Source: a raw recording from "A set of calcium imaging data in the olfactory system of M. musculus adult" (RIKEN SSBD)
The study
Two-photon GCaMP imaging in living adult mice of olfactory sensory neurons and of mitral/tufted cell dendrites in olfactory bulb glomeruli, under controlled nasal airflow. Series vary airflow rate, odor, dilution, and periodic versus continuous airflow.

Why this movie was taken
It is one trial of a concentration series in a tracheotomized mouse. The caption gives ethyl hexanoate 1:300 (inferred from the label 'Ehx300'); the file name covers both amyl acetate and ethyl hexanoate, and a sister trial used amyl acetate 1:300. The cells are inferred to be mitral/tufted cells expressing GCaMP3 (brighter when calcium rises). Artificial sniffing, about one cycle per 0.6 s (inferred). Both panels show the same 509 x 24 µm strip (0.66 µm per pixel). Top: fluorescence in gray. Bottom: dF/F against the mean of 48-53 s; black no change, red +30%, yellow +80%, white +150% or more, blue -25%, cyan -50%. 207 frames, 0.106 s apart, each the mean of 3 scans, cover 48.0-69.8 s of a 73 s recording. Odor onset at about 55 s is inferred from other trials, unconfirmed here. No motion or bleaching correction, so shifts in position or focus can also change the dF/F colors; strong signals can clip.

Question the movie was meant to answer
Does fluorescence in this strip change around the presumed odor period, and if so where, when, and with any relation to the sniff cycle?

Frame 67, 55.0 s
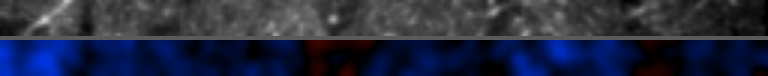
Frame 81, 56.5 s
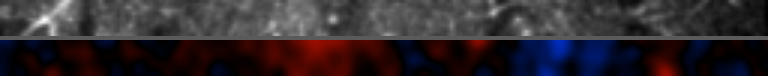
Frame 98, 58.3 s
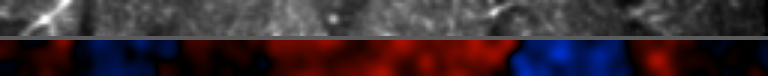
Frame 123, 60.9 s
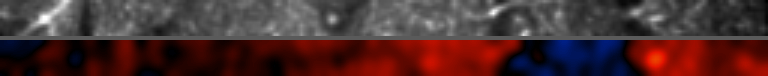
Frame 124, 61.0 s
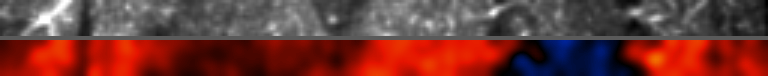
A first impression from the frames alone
One sharply bounded glomerular territory stays suppressed for about 10 s, outlasting the presumed odor, and largely loses its sniff rhythm. Seen: signal falls about 7-10% at 54.8-55.0 s, with almost no rhythm from 56.3 to 60.8 s. It only returns to baseline during the burst, then falls again until about 65.7 s. Both edges stay sharp while neighbours rise. Inference: long-lasting inhibition recruited by other glomeruli, or direct odor suppression of its sensory axons. Notes report that the sister amyl acetate trial excites this territory, which would make its response sign odor-specific. The near end escapes in about 1.5 s, so suppression lifetime differs between glomeruli in one trial.

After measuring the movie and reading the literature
One odor silences a single glomerulus for seconds
In one trial in one mouse, ethyl hexanoate darkened one patch of the smell-processing brain and erased its breathing-linked flicker for about five seconds, and the patch stayed partly dark for several seconds more, while a related odor made the same patch glow strongly.

This is one zone in one trial; no repeat, blank, sensory-axon or drug test exists here, so its cause is untested. The suppressed patch itself is real. It spans about 77 um, a plausible glomerulus, and amyl acetate strongly excites the same patch, by about 115-128%. With ethyl hexanoate it drops at 54.7-55.0 s and sits 8-9% below baseline on the dF/F panel until 60.8 s. The left edge is about 5 um wide. Split into columns, 9 of 9 in the patch dim by more than 8% on the gray panel, and 8 of 9 keep under a quarter of their rhythm; 0 of 55 columns outside do both.

Before odor the patch brightens with each artificial sniff by about 6% on the gray scale. From 56.3 to 60.8 s that amplitude is 0.3-0.6%, indistinguishable from noise. The level falls by less than a fifth, so dimming does not explain it. The loss is not wholly private: the left neighbour and far-left end keep most of their rhythm, but the right side and far-right end lose much of theirs without dimming. What is particular to the patch is dimming and rhythm loss together. Drift is under 1 px, and a simulated 1 px shift alters the patch by under 1%. Scan averaging treats all columns alike and cannot create it.

After 61 s, the presumed odor end judged from the sister movie, the main part stays below baseline through the burst, correcting the first reader, and then 5-7% down until about 65.7 s, with one third of the rhythm restored. At 64-65.7 s all 9 columns lie below their lowest pre-odor window, against 3 of 55 outside. Recovery is patchy. The far-left end escapes by 57 s. In the sister trial another zone is released sharply at 61.0 s, so indicator decay need not impose a tail.

The adjacent left neighbour is not yet excited when the patch falls, so it is a poor source of inhibition, though a gap strip is already 7% up. Reduced sensory drive (about 50%) and inhibition from glomeruli outside this thin strip (about 40%) remain close. I lean to reduced drive because two-colour imaging elsewhere found suppressive output calcium nearly always accompanied by suppressed glutamate input (PMC8059884); another study attributes suppression to inhibition (PMC11908152).

Odor suppression of output glomeruli and odor-dependent loss of sniff coupling are known. The likely source paper (Iwata, Kiyonari and Imai 2017, an inference) could not be opened. This is a clean single case of a known kind; the tail is its most interesting part.

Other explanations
1. Interglomerular or other postsynaptic inhibition, largely from outside the 24 um strip: about 40%. For: early +7% in the gap strip; x 0-80 and x 100-168 dip at the same moment, as a broad inhibitory or shared input change could produce; rhythm also shrinks on the right and far right where the level rises. Against: the adjacent left neighbour becomes active after the drop. A mixed account, reduced input during odor then inhibition recruited by the 61 s burst, is not excluded.
2. Motion or focus: under 3%. Drift at most 0.9 px, simulated 1 px under 1%, opposite sign across a 5 um edge.
3. Bleaching or slow drift: under 3% for the odor phase. The zone returns to -1.5%. The far-left end does sag late in both movies (-5 to -6%), so drift may add to the tail.
4. Decay of leftover elevation from an earlier trial: about 3%. Main/sister baseline ratio 2.05 lies within 1.72-2.13 of other zones.
5. Blood-volume absorption: about 3%; not expected to follow a glomerular edge (inference).
6. Tail is chance fluctuation: about 7%. It exceeds every baseline window in 9 of 9 columns, but the baseline is only 6.5 s and it is one trial.
7. GCaMP3 decay as the cause of the tail: unlikely; another zone leaves suppression abruptly at 61.0 s in the sister movie.
8. Change in the sniff pump itself: unlikely, because the left neighbour and far-left end keep the rhythm in the same window.

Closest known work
Nearest opened: PMC8059884 (passages): glutamate and calcium imaging of MT glomeruli; suppressive MT calcium nearly always accompanied by suppressed glutamate input; the same glomerulus can be sniff-coupled for one odor and not another; odors can decrease the glutamate signal. Same: odor-specific suppression in a glomerulus. Left as new: at most this instance, with near-total loss of the airflow-driven baseline rhythm and a dim tail after presumed odor end.
PMC11908152 (passages): MT glomeruli in awake mice; suppression scales with population excitation (r = -0.67), attributed to intra/interglomerular inhibition. Differs: amplitude and concentration, not rhythm or post-odor duration. It favours rival 1.
PMC7335155 (passages): GCaMP3 in sensory axons and cells; mentions inhibitory responses in both; main topic mixture antagonism.
PMC3610170 (passages): MT glomerular imaging and sniff-driven dynamics; nothing matching found.
PMC6367436 (abstract only): sparse strong lateral inhibition.
Inagaki et al. 2020 and Economo et al. 2016: seen only as citations.

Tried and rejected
Motion/focus, duplicate frames and saturation, earlier-trial elevation: rejected or not supported. Rhythm loss as frequency shift: rejected for x 570-622 (scan 1.3-2.1 Hz, peak at most 0.36% on the dF/F scale); harmonics do not rise. Rhythm loss as dimming alone: rejected, level falls under a fifth but rhythm over nine tenths. Projection, averaging, excerpting: averaging 3 scans gives about 5.7 frames per sniff, enough for this rhythm, and applies equally to all times and columns, so it cannot make a zone- and time-limited loss; the 4 um blur and gray smoothing could only soften edges; the fixed 48-53 s baseline can shift the level but not the rhythm; the 24 um strip hides the rest of the glomerulus and its neighbours, which limits the cause; the excerpt ends at 69.8 s, so full recovery is not seen. Leak from the bright left neighbour: slope 0.10 at 60.8-64 s, so the partial rise at 61-62 s could be partly neighbour light. My first claim that neighbours keep their rhythm was too broad: only the left side does. My colour inversion is approximate (true endpoints), so dF/F values are good to roughly a tenth.

